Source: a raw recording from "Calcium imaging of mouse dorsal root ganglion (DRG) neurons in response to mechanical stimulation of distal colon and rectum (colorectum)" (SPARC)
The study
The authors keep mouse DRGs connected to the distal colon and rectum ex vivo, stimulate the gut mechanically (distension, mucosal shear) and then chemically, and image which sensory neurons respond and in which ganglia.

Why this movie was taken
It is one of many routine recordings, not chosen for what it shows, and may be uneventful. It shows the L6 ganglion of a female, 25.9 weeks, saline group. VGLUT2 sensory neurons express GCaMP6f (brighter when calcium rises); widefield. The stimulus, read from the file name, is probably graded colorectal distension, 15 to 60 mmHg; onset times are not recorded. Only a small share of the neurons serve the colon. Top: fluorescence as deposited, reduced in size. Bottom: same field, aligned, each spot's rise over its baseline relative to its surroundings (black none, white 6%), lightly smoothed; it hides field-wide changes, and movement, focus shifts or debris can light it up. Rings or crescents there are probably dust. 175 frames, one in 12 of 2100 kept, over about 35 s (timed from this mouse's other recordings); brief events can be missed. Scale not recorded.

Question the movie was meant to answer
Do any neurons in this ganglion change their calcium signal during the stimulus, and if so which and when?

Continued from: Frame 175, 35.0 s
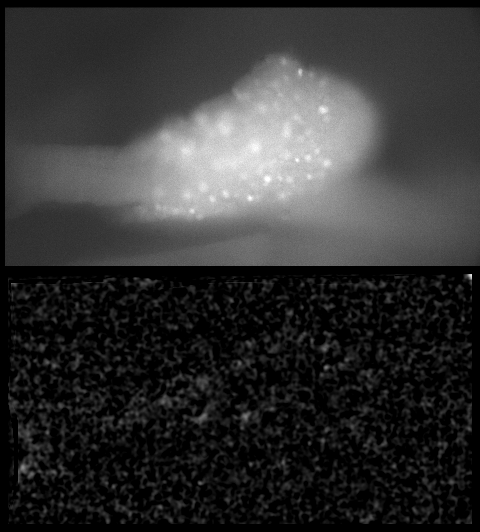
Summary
Stretch-sensitive colonic afferents convert wall tension into spikes. Spikes that invade the soma in the ganglion admit calcium, and GCaMP6f brightens. Here the whole ganglion was pulled and released four times, at about 4.6 to 9.6, 11.0 to 16.0, 17.6 to 22.6 and 24.0 to 29.1 s. Each pull lasted 5.0 s. Other recordings of this ganglion show the same four pulls, and an earlier protocol used 5-second steps of 15, 30, 45 and 60 mmHg (PMC6513768), so the pulls probably mark four distension steps. Most VGLUT2 somata only moved with the tissue.

One small neuron in the lower-margin cluster answered the second, third and fourth steps, with half-rises near 13.5, 18.3 and 24.7 s, and decayed over about a second after each release. A second, toward the rounded end, answered the fourth step from about 25 s, fell by 30.4 s, then gave small rises near 31.6, 33.2 and 34.4 s. A blurred mid-ganglion patch rose in the last three steps and faded before the second and fourth ended.

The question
Yes. Two neurons changed clearly, and the mid-ganglion patch is probably a third, out of focus. The 22.1 s frame shows the first neuron and the patch, 28.6 s shows both neurons, and all are near background at 0.0 s. Focus shifts do not explain them: tissue edges jump within about 0.2 s, whereas these signals rise and fall later, while the tissue is still. The spot on the lower, trunk-side margin steps with the tissue and is not counted. Step times are inferred from movement, and rising pressure is assumed from the usual order, so thresholds are provisional. A faint rise in the first neuron during the first step, about 2%, cannot be separated from movement.

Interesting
1. The first neuron's delay fell from more than 2 s in the second step to about 0.6 s in the third and fourth, and in the third its signal eased from about 11% to 8%. That suits a slowly adapting afferent driven harder as pressure rises. In the earlier study, afferents answering 30 mmHg and above but not 15 were classed as high-threshold muscular. In two other recordings of this ganglion the same place responded mainly to the fourth step and weakly to the third, so sensitivity or focus varies. Confidence is moderate; repeated steps in random order with a logged pressure would test it.

2. The second neuron answered only the last step here, but at another focal depth the same place responded to the last three. Its threshold may shift between runs, or neighbouring cells may overlap in the blur. Its late rises could be after-discharge or spontaneous firing. Confidence is low; longer recording after the last step and confocal or two-photon imaging would help.

3. The mid-ganglion patch is a sharp, strongly responding soma at another focal depth, which supports a real, partly adapting afferent. Confidence is moderate; imaging several depths at once and retrograde colonic labelling would show whether it and the others serve the colon.

